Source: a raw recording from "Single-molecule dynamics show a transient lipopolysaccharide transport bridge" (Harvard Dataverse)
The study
The authors label one subunit at a time (LptA, B, C, D or E) of the machine that carries lipopolysaccharide from the inner to the outer membrane, and follow single molecules in bacteria (inferred to be live Escherichia coli) by TIRF, which lights only the side of each cell next to the coverslip.

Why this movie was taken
It is one of several recordings made to compare labelled LptB, the cytoplasmic ATPase of the inner-membrane complex, in cells with and without induction of extra wild-type LptC. Here arabinose was added, according to the file name (dose unknown). Yellow to white: labelled LptB (dye unknown). Blue: cell bodies from one phase-contrast still taken about 25 s earlier and repeated in every frame, so it cannot show change and may be slightly offset. 150 frames, 0.10 s apart, 0 to 15.2 s, the start of a 51 s recording; no stimulus during it. Spot-rich 30.7 µm crop, 0.080 µm per pixel, smoothed, static background subtracted, fixed contrast with the brightest objects saturated, no bleach or drift correction. Spots may vanish by bleaching, blinking or leaving the lit zone; some may be dye on the glass. Brightness and spot counts are not comparable between movies.

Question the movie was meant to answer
Where are LptB spots, and how do they move or persist from frame to frame, when extra LptC is induced?

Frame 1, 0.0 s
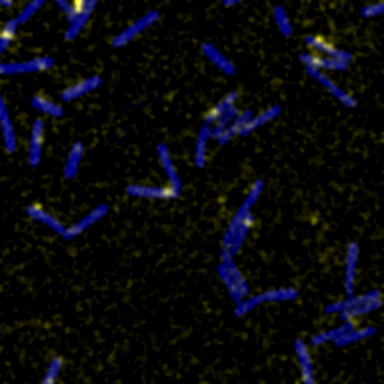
LptB is the motor of the lipopolysaccharide (LPS) export machine. From other work, two LptB subunits sit under LptF and LptG in the inner membrane, and their ATP cycle draws LPS out of the bilayer and pushes it onto LptC. LptC passes it to LptA, whose linked domains can span the periplasm to LptD and LptE in the outer membrane. A complex docked to such a bridge should be held nearly still, because outer-membrane proteins barely diffuse, whereas an undocked one should wander in the inner membrane, and LptB without its partners should move too fast through the cytoplasm to form a spot at this frame rate. Extra LptC could fill complexes lacking it, or compete for LptA if it is free, so LptB's mobility and persistence are the readout.

At the start, the rods, single or in small clusters, carry few distinct LptB spots: some lie along cell flanks, others near poles or where cells touch, and many cells show only faint patches or none. That fits sparse labelling seen on one cell face, not absence of LptB. The brightest patches probably hold several molecules or stray dye, and weaker spots on bare glass show that not every spot is cellular. One frame cannot yet separate docked from diffusing LptB.

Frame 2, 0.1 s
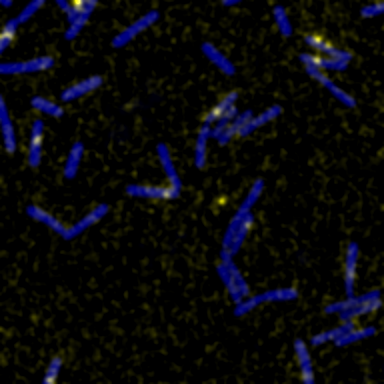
Over this first tenth of a second, several LptB molecules or groups stay where they were, as expected if their complexes are docked on bridges. LptB signal remains in the cells at the upper right, at the junction of two angled rods, and on the flank of the central pair, where it dims but barely shifts. One interval cannot prove docking, because a slowly diffusing complex, or stray dye under a cell, would also look still.

Elsewhere LptB is less steady. The spot on the upper cell of the middle cluster moves roughly 0.2 µm along the cell, close to what localization noise or two neighbouring molecules trading brightness could produce. A polar spot on one left-hand V-shaped pair disappears, while signal strengthens at mid-cell in a nearby short rod. On bare glass, one spot brightens and another vanishes, so such changes need not mean that LptB has left its complex. Any effect of extra LptC cannot be judged yet.

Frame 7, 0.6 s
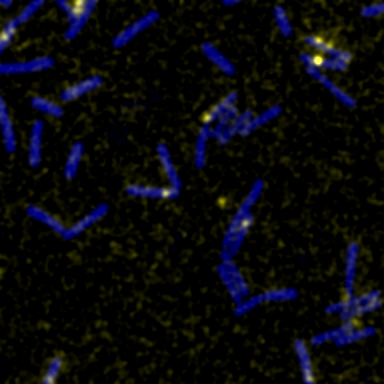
Two behaviours of LptB are now separating: some molecules hold their place for half a second, while others creep, change place or vanish. LptB in the upper-right cells is as steady as the spot on bare glass, jittering by only about 0.05 µm, as a docked complex or a stuck dye would. LptB near the junction of the two angled rods wanders within about 0.2 µm, and on the flank of the central pair it shifts about 0.3 µm along the cell, which slow diffusion in the inner membrane explains as well as a loose hold. The junction signal fades and then recovers in the same place, which favours blinking over departure. One upper-right spot brightens to saturation without moving, perhaps because a second LptB arrived.

In the upper cell of the middle cluster, LptB signal ends about 0.9 µm away, near the pole. This was not a smooth glide: at 0.4 s both sites are lit, then only the polar one remains, so two molecules trading brightness is likelier than one fast-diffusing complex. The mid-cell spot in the left-hand short rod lasts until about 0.4 s and is gone by 0.6 s, through bleaching, blinking or release.

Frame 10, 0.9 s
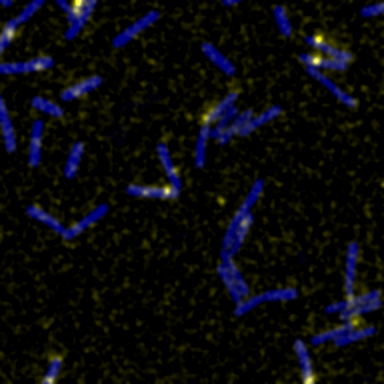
Most distinct LptB molecules or groups still lie near their first sites, now for close to a second, but that is too short to tell docking from slow wandering. In other work small inner-membrane proteins diffuse at about 0.05 to 0.40 µm² per second (PMC4276291), and one at the slow end would drift only about 0.3 µm along the cell in this time. The spot on bare glass is also still, so stillness has a non-biological source too. At the pole in the middle cluster, LptB dims, brightens and dims again without moving or returning to its earlier site, so its flicker is probably dye blinking or motion in depth rather than exchange of complexes.

In the lower of the bright upper-right cells, the saturated LptB spot holds until 0.8 s, then dims in place. A second LptB may have bleached or left, but blinking would explain both its rise and fall, so the earlier arrival idea is weak. LptB on the flank of the central pair also fades without drifting away.

A new LptB spot appears near one end of a left-hand rod at 0.8 s and remains there at 0.9 s, either captured by a bridge or recovering from a dark state.

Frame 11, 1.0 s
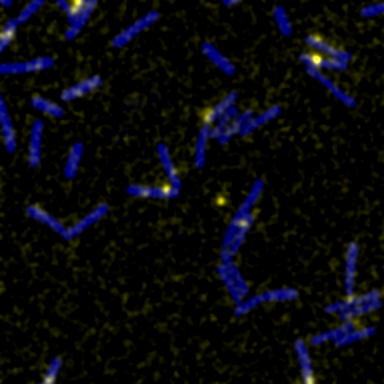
LptB mostly keeps its sites over this tenth of a second, and what changes is how brightly each site reports. In the lower of the bright upper-right cells, LptB returns to saturation at the same place, while its neighbour in the upper cell dims sharply without a new spot appearing nearby. The recovery argues against permanent bleaching as the cause of the earlier dimming and favours blinking or small motion in depth. LptB on the flank of the central pair also regains signal where it had faded, as expected if a complex stayed docked while its dye flickered. The spot on bare glass brightens too, so such swings need no LPS-transport event.

The recent LptB spot near the end of the left-hand rod is now only faint, weakening the idea of a lasting capture by a bridge. A spot among the lower-right cells also fades. Release, blinking or bleaching could explain either loss.

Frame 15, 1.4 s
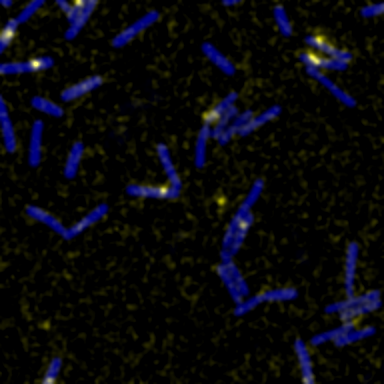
LptB mostly stays close to its sites over these 0.4 s, but slow motion is beginning to show. LptB near the rod junction has shifted about 0.3 µm away from the junction since the start, and LptB on the central flank has crept about 0.35 µm along its cell, while the bare-glass spot has stayed within its 0.05 µm jitter. Slow diffusion in the inner membrane fits these two better than firm docking, though neighbouring dyes changing brightness could add to the shift.

Two other sites show unresolved motion or exchange. At the pole in the middle cluster, the LptB signal extends inward, splits into two maxima about 0.6 µm apart at 1.3 s, then becomes broad and dim. Two neighbouring complexes flickering independently fit best, although short-range diffusion is possible. In the lower bright upper-right cell, LptB is compact until 1.2 s, then stretches by 1.4 s, either from movement during the exposure or because a second molecule has lit up beside it.

Near one end of the horizontal left-hand rod, LptB strengthens from a faint patch by 1.2 s and persists. If this is the site lit at 0.8 s, its return favours blinking of a retained complex over the release considered earlier. The effect of extra LptC remains untested without the uninduced comparison.

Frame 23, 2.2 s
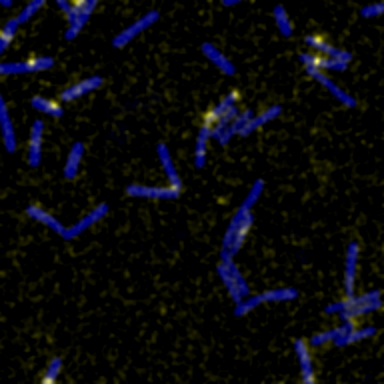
An LptB group in the horizontal arm of the two angled rods now behaves like an undocked or newly released complex. It holds its place until 1.8 s, then shifts about 0.9 µm toward the junction through intermediate positions at 1.9 and 2.1 s. That progression fits diffusion in the inner membrane better than two fixed dyes trading brightness, although several flickering neighbours could mimic it. LptB on the central flank also creeps roughly 0.5 µm along the cell while fading and recovering, and LptB in the horizontal left-hand rod moves about 0.4 µm inward from the end where it lit up, so its hold there looks loose as well.

LptB in the upper-right cells mostly stays put. The stretched signal in the lower one resolves at about 1.5 s into two sites roughly 0.6 µm apart, then becomes compact again at the original site, as expected if a second LptB lit briefly beside a held one. At 2.1 s, LptB is lit in a short left-hand rod and at the far pole of the middle cluster's upper cell, and both spots persist at 2.2 s. Capture, arrival in the lit zone or recovery from a dark state could explain them.

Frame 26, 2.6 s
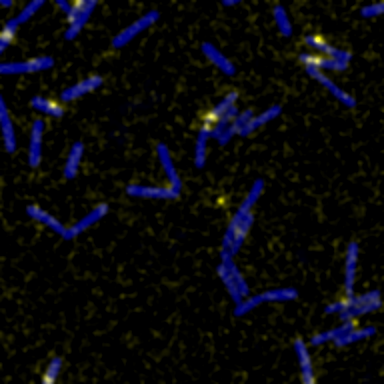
LptB in the lower bright upper-right cell again resolves into two sites about 0.6 µm apart. A second spot lights up toward the cell's near end at 2.3 s while the original stays put, and both persist to 2.6 s. This favours a second LptB-bearing complex over movement of the first. In the middle cluster, the LptB patch at the pole splits into two maxima, now about 0.9 µm apart. The outer one lies where the upper cell meets the vertical rod below it, so it may be LptB in that neighbouring cell rather than a second complex in the same one.

Elsewhere, retention varies. LptB at the cluster's far pole is gone by 2.3 s, so it was a brief visit or a blink, whereas LptB in the short left-hand rod keeps its site for half a second, which docking would predict but slow wandering also allows. LptB in the horizontal left-hand rod fades in place. At the rod junction, LptB shifts back about 0.4 µm, then almost disappears, compatible with an undocked complex wandering, though dimness makes its position uncertain.

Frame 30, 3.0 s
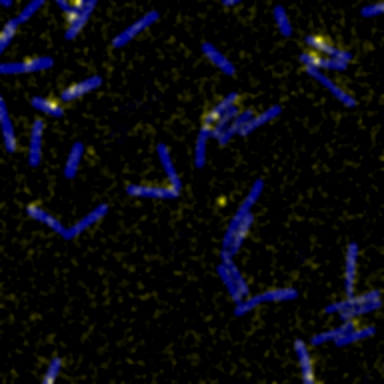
LptB in the lower bright upper-right cell now looks like one held complex with a looser neighbour. The two sites merge into a single bright patch at 2.7 and 2.8 s, then separate along a different direction. By 3.0 s one maximum lies at the original site and the other about 0.6 µm away, toward the adjacent cell. My 2.6 s reading of two complexes still fits, but the second probably moves; a third dye lighting up in that neighbouring cell is the alternative.

LptB in the short left-hand rod dims at 2.8 s and returns to the same place, as a retained, blinking complex would. This site has now lasted about 0.9 s. In the middle cluster, polar LptB stays bright until 2.8 s, then dims without drifting away.

LptB reappears in the horizontal left-hand rod, close to where it had faded, and a spot lights up in the neighbouring oblique rod at 3.0 s, too late to judge its persistence. Two lower-right spots fade.

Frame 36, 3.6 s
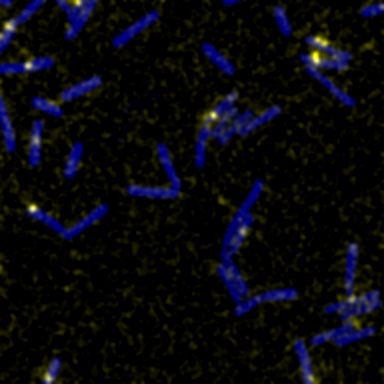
LptB in the horizontal left-hand rod keeps its signal while showing that its hold is loose. It stays within about 0.1 µm through this interval, but lies some 0.7 µm further in from the rod's end than at 1.3 s, so the same LptB has probably crept along the inner membrane between flickers, although successive neighbours could mimic this. LptB in the short left-hand rod flickers at one site until 3.5 s and is very faint at 3.6 s, about 1.5 s after it appeared. A single dim frame cannot separate release from bleaching or a dark state. The spot on bare glass shows how ambiguous such dips are, nearly vanishing at 3.3 s, returning in place at 3.4 s and fading again.

In the vertical rod nearby, LptB lights up by 3.2 s and stays within about 0.5 µm, while the oblique rod's spot fades quickly, so it was no lasting capture. LptB also strengthens at the outer pole of the left-hand V-shaped pair.

In the upper-right cells, the lower LptB sites merge again by 3.2 to 3.3 s, as expected if one complex moves beside a held one, though unequal flicker could mimic this.

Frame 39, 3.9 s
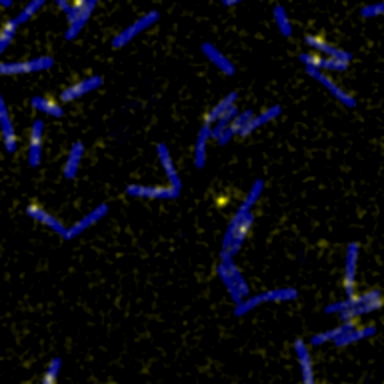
LptB in the short left-hand rod recovers from its one-frame dip: it is bright again from 3.7 s within about 0.3 µm of its earlier site, after roughly 1.9 s there. Blinking or motion in depth of the same complex explains so quick a return better than release and a fresh capture. LptB in the horizontal left-hand rod instead dims while shifting about 0.3 µm further inward, continuing its slow movement along the cell.

At the pole in the middle cluster, the LptB signal persists at 3.7 s, then is lost within one frame without a visible track away. A weak signal returns by 3.9 s about 0.6 µm toward the cell end. A dark state or bleaching explains so abrupt a loss better than gradual drift, with the weak signal perhaps a flickering neighbour; fast release remains possible.

In the lower bright upper-right cell, the elongated LptB patch becomes compact by 3.7 s and stays at its original site, as expected if one complex is held and the looser one has left or gone dark. LptB also stays in place in the vertical left-hand rod and on the central flank, despite flicker. The bare-glass spot brightens to saturation in place, so sudden brightening alone does not show complex assembly.

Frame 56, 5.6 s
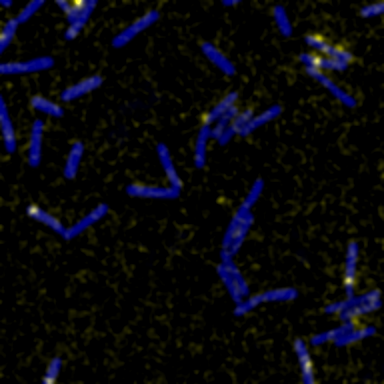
LptB keeps its firmest hold in the lower bright upper-right cell, at its original site throughout, now more than 5 s despite flicker, as expected for a docked complex. Elsewhere LptB persists for seconds while wandering. At the outer pole of the left-hand V-shaped pair it stays lit for most of the interval but roams over about 0.4 µm, and in the upright lower-right rod it drifts a similar distance, dims at 5.3 s and returns. Loose retention or slow diffusion in the inner membrane explains such stays better than firm docking.

LptB on the central flank fades by 4.5 s and stays dark, so bleaching or release is likelier than another short blink. In the short left-hand rod, LptB persists until 5.1 s, about 3 s in all, while creeping perhaps 0.5 µm along the cell, then is gone by 5.3 s. In the horizontal left-hand rod, LptB is next seen about 0.8 µm further along at 4.0 to 4.3 s, either the same molecule moving or another lighting up, and then the rod goes dark.

At the middle cluster's pole, the inner LptB site relights at 4.2 s and the outer one is clear again by 5.6 s. That weakens permanent bleaching as the cause of the earlier loss and supports flickering neighbours, although short-range motion remains possible.

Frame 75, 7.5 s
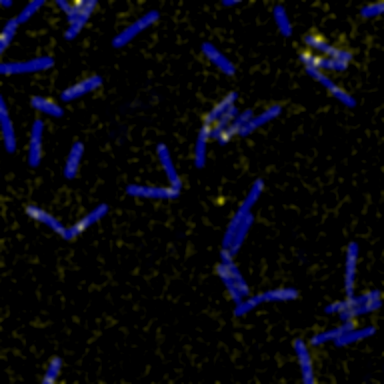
LptB turns over at several sites while a few keep their hold. In the lower bright upper-right cell, LptB occupies its original site throughout, now over 7 s, as a docked complex should. It brightens and broadens at 5.9 s, is compact at 6.9 to 7.2 s, then gains a second maximum about 0.9 µm away toward the cell's near end, probably a mobile or flickering neighbour. In the adjacent upper cell, LptB holds at one end, while two weaker signals shift some 0.4 to 0.6 µm along the cell and dim by 6.9 s, as undocked complexes moving in the inner membrane would.

LptB in two upright lower-right rods stays within about 0.4 µm, one until 7.0 s and the other until 6.6 s with a brief return, then fades without a visible track, so bleaching, darkening or release remain open. The V-shaped pair's outer polar LptB dims from 6.9 s after about 4 s near that pole, while LptB lights up in the opposite arm from 7.0 s. LptB cannot pass between separate cells, so this is another molecule. Another site builds from 6.9 s near a lower cell end in the middle cluster and persists to 7.5 s, through capture or dye recovery. The bare-glass spot persists too, so longevity alone still cannot prove docking.

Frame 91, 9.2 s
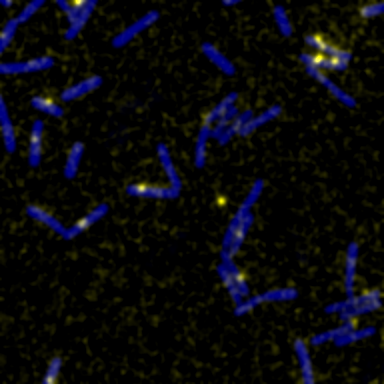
LptB keeps its firmest hold in the lower bright upper-right cell, where the original site has lasted more than 9 s and brightens again after dimming at 8.7 s. The neighbour toward the cell's near end merges with it at about 8.1 s and is no longer distinct by 8.7 s. A separate LptB site lights up about 1.4 µm away, toward the far end, at 8.4 s and stays to 9.2 s. No track links the two, so a second complex is likelier than movement of the first. A new spot also lights up at 9.1 s on the edge of the lower central pair of cells, through capture, dye recovery or landing of stray dye.

LptB in the right arm of the V-shaped pair has stayed lit for about 2 s but shifts about 0.5 µm along the cell near 8.0 s and partly back, so slow wandering fits it better than firm docking. In the middle cluster, the lower-end site ends between 8.7 and 8.9 s after roughly 1.8 s, with little drift. LptB at the oblique cell's pole disappears and returns in place before fading, favouring blinking.

LptB brightens near the outer end of the horizontal angled rod and in a short left-hand rod by 9.2 s. The bare-glass spot fades and recovers too, so neither is proven capture.

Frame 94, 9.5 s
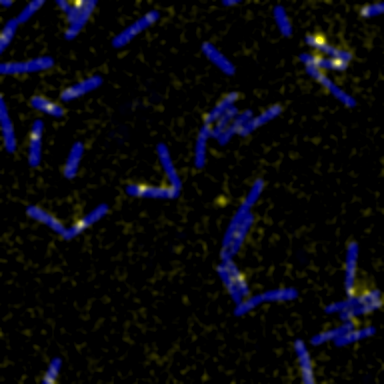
LptB in the lower bright upper-right cell keeps two separate sites, but their brightness reverses. The original site dims stepwise from saturation at 9.2 s to a faint patch at 9.5 s, while the one toward the far end stays bright and creeps about 0.25 µm. With no signal crossing the gap, flicker or loss of one of several dyes at the original site explains this better than transfer. The far-end site, now over 1 s old, is retained at most loosely. In the adjacent upper cell, LptB gathers into a compact, saturated spot. At the edge of the lower central pair, the spot that lit at 9.1 s stays without measurable shift.

LptB also stays lit in the right arm of the V-shaped pair, now about 2.3 s, and in the horizontal angled rod, so that recent arrival is more than a single-frame blink. In the short left-hand rod, LptB dims and creeps about 0.4 µm, suggesting looser retention. LptB lights up at the lower end of an upright lower-right rod at 9.4 s and persists at 9.5 s, too briefly to call capture.

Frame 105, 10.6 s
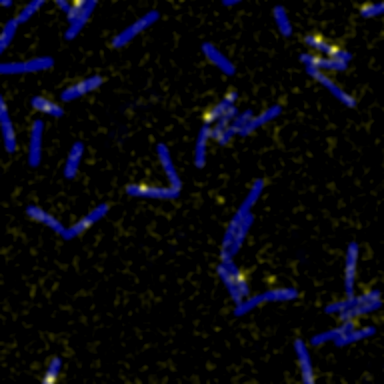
LptB's original site in the lower bright upper-right cell is bright again in place by 9.6 s, one frame after its dimmest point, and stays lit. Blinking therefore explains that dimming better than permanent loss, and the site, now active for over 10 s, remains the best candidate for a docked complex. The far-end LptB stays bright until 10.0 s and is gone by 10.2 s. Signal then builds up to 1 µm away in the adjacent upper cell; LptB cannot pass between separate cells, so this is probably another molecule, unless the overlay is misaligned. Below them, LptB at the near end of the oblique rod holds from 9.6 to 10.4 s, then fades.

At the edge of the lower central pair, the spot that lit at 9.1 s has not moved, so it is now a second strong candidate for docking, or a dye stuck beside the cell. In the right arm of the V-shaped pair, LptB stays bright until 10.2 s, about 3 s in all, then dims while shifting about 0.3 µm; release, bleaching and blinking all remain possible. LptB in the horizontal angled rod persists despite flicker, while the lower-right arrival was gone by 9.7 s, so it was not a lasting capture. A second bare-glass spot has lit up, so new spots inside cells need not be assembling complexes.

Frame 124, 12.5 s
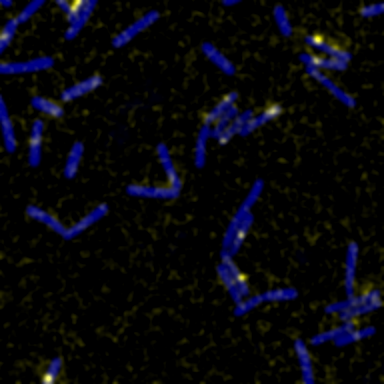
LptB keeps its hold at the best-retained sites while visits of one to two seconds end elsewhere. In the lower bright upper-right cell, the original site still flickers in place past 12 s, strengthening the case for a docked complex, and the spot at the edge of the lower central pair has not moved for over 3 s. In the adjacent upper cell, LptB at one end also stays, whereas the neighbouring spot glides about 0.7 µm along the cell by 11.9 s and is back by 12.4 s through intermediate positions, as a complex wandering in the inner membrane would.

LptB in the horizontal angled rod keeps its site until 11.2 s, about 2 s in all, then is lost by 11.6 s without a visible track. A short left-hand rod holds LptB for about 1.3 s. At the lower cell end in the middle cluster, LptB lights at 10.8 s and again from 11.8 s, close to where it shone before 8.9 s, through blinking or repeated capture. Both bare-glass spots also go dark, so these endings need not be release.

LptB lights up near the outer pole of the middle cluster's right-hand rod at 11.6 s and stays to 12.5 s, wavering by about 0.5 µm, as loose polar retention or flickering neighbours would.

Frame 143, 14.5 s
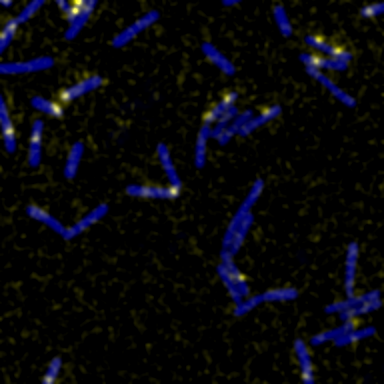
LptB keeps its longest-held sites while others light up again at cell ends. In the lower bright upper-right cell, the original site persists past 14 s, still the best candidate for a docked complex, and the spot at the edge of the lower central pair stays put, now over 5 s. In the upper cell of the upper-right group, LptB holds at one end, while a second site about 1.7 µm away is lit from 13.3 to 13.7 s, darkens, and returns in nearly the same place by 14.3 s. This lies where the wandering LptB was last bright at 12.4 s, so a blinking complex paused there, or a second molecule, could explain it.

LptB in the middle cluster's right-hand rod creeps about 0.5 µm inward from the pole by 13.9 s and stays near there, as loose retention would allow, though two flickering neighbours could mimic it. The cluster's upper cell lights near both poles, flickering independently. LptB in the short left-hand rod has been lit near one end since about 12.6 s, wavering by only 0.2 to 0.3 µm.

LptB at the angled rods' junction persists from about 13.7 s through capture or dye recovery, and a mid-rod spot in the horizontal arm lasts from 13.9 to 14.4 s. In the leftmost long rod, LptB lights from about 13.8 s and moves about 0.5 µm along the cell, too far for a docked complex.

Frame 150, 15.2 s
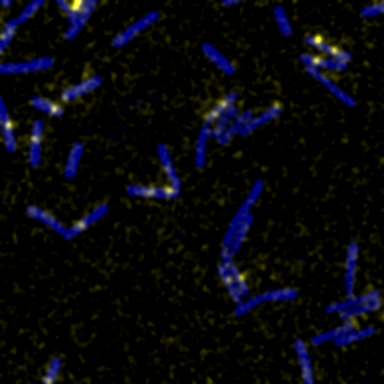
LptB ends this segment with both behaviours, firm hold and loose wandering, visible side by side. In the lower bright upper-right cell, the original site still reports LptB at 15.2 s, and so does the held end of the cell above; with the spot at the edge of the lower central pair, now 6 s old, these are the best candidates for docked complexes. In the short oblique left-hand rod, LptB fades at 14.9 to 15.0 s and returns in nearly the same place, as a retained, flickering complex would.

Looser retention shows in the leftmost long rod, where LptB creeps another 0.5 µm by 14.9 s, about 1 µm since 13.9 s, and then pauses. In the middle cluster's right-hand rod, LptB moves roughly 0.9 µm back toward the pole through intermediate positions. That favours slow motion in the inner membrane over two flickering neighbours. LptB at the angled rods' junction likewise slides about 0.4 µm along the horizontal arm, away from the corner.

LptB is also lit again in mid-arm of that rod by 15.1 s, and in the V-shaped pair's right arm at 15.2 s, too late to call capture. Whether extra LptC changed this mixture cannot be judged without the uninduced cells.

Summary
LptB powers LPS export: with LptF and LptG it uses ATP to draw LPS from the inner membrane toward LptC. From other work, LptA bridges can link this complex to the outer membrane, where it should be nearly immobile; another envelope-spanning bridge is known to impose outer-membrane stillness on inner-membrane proteins (PMC5852019).

Over 15.2 s, LptB showed a range of behaviour. Sites in the two bright upper-right cells stayed lit throughout, and one at the edge of the lower central pair stayed from 9.1 s to the end. Two of these jittered no more than the bare-glass spot, about 0.04 µm; the lower upper-right site jittered slightly more, probably because a neighbour overlapped it. Most other LptB seen for over a second crept several tenths of a micrometre along its cell, at very roughly 0.03 µm² per second, slower than the 0.05 to 0.40 reported for a small inner-membrane protein (PMC4276291). LptB in the angled rods shifted 0.9 µm between 1.8 and 2.2 s, one in the leftmost long rod moved 1 µm between 13.9 and 14.9 s, and one in the middle cluster's right-hand rod moved 0.9 µm between 14.5 and 15.2 s. Many sites flickered or ended without a visible track, so docking, release and dye darkening were often inseparable.

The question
This movie answers partly. With arabinose added, LptB appears along cell flanks, near poles and where cells touch. A few sites persist without moving, whereas most creep, flicker or vanish. The 1.8–2.2 s and 13.9–15.2 s intervals best support motion.

One-second holds within 0.3 µm are not evidence of docking, because a slow inner-membrane complex could stay that close. Multi-second stillness at the level of the bare-glass spot is better evidence, but the bright patches may contain several molecules, and the bare-glass spot itself persisted for 11 s. Extra LptC's effect, and whether LptC was actually made, cannot be judged here: two uninduced recordings also show both still and wandering LptB, so the mixture alone is not a sign of extra LptC.

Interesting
1. LptB repeatedly relights at the same place, as at the lower cell end in the middle cluster (7.0 to 8.8, 10.8 and 11.8 to 13.2 s). This could be a blinking, retained complex or successive molecules using one bridge. I am fairly sure of the recurrence, not its cause. Two-colour LptB labelling and fixed-cell blinking controls would separate these.

2. Some cells, such as the isolated short rod left of the angled rods, show no lasting LptB spot in the whole movie, while neighbours show several. Uneven labelling is likeliest; uneven LptC induction is a guess, as arabinose promoters can respond all-or-none in other work (PMC3935871). Confidence is low. A per-cell LptC reporter and total-LptB stain would test this.

3. LptB often creeps along a cell and then pauses (leftmost long rod, 1 µm by 14.9 s; upper-right upper cell, 0.7 µm out and back between 10.5 and 12.4 s). It may alternate between wandering and capture, or simply diffuse slowly. Confidence in the movement is moderate, in capture low. Sparser labelling, tracking and LptA depletion would test it: depletion should shorten the holds if bridges cause them.

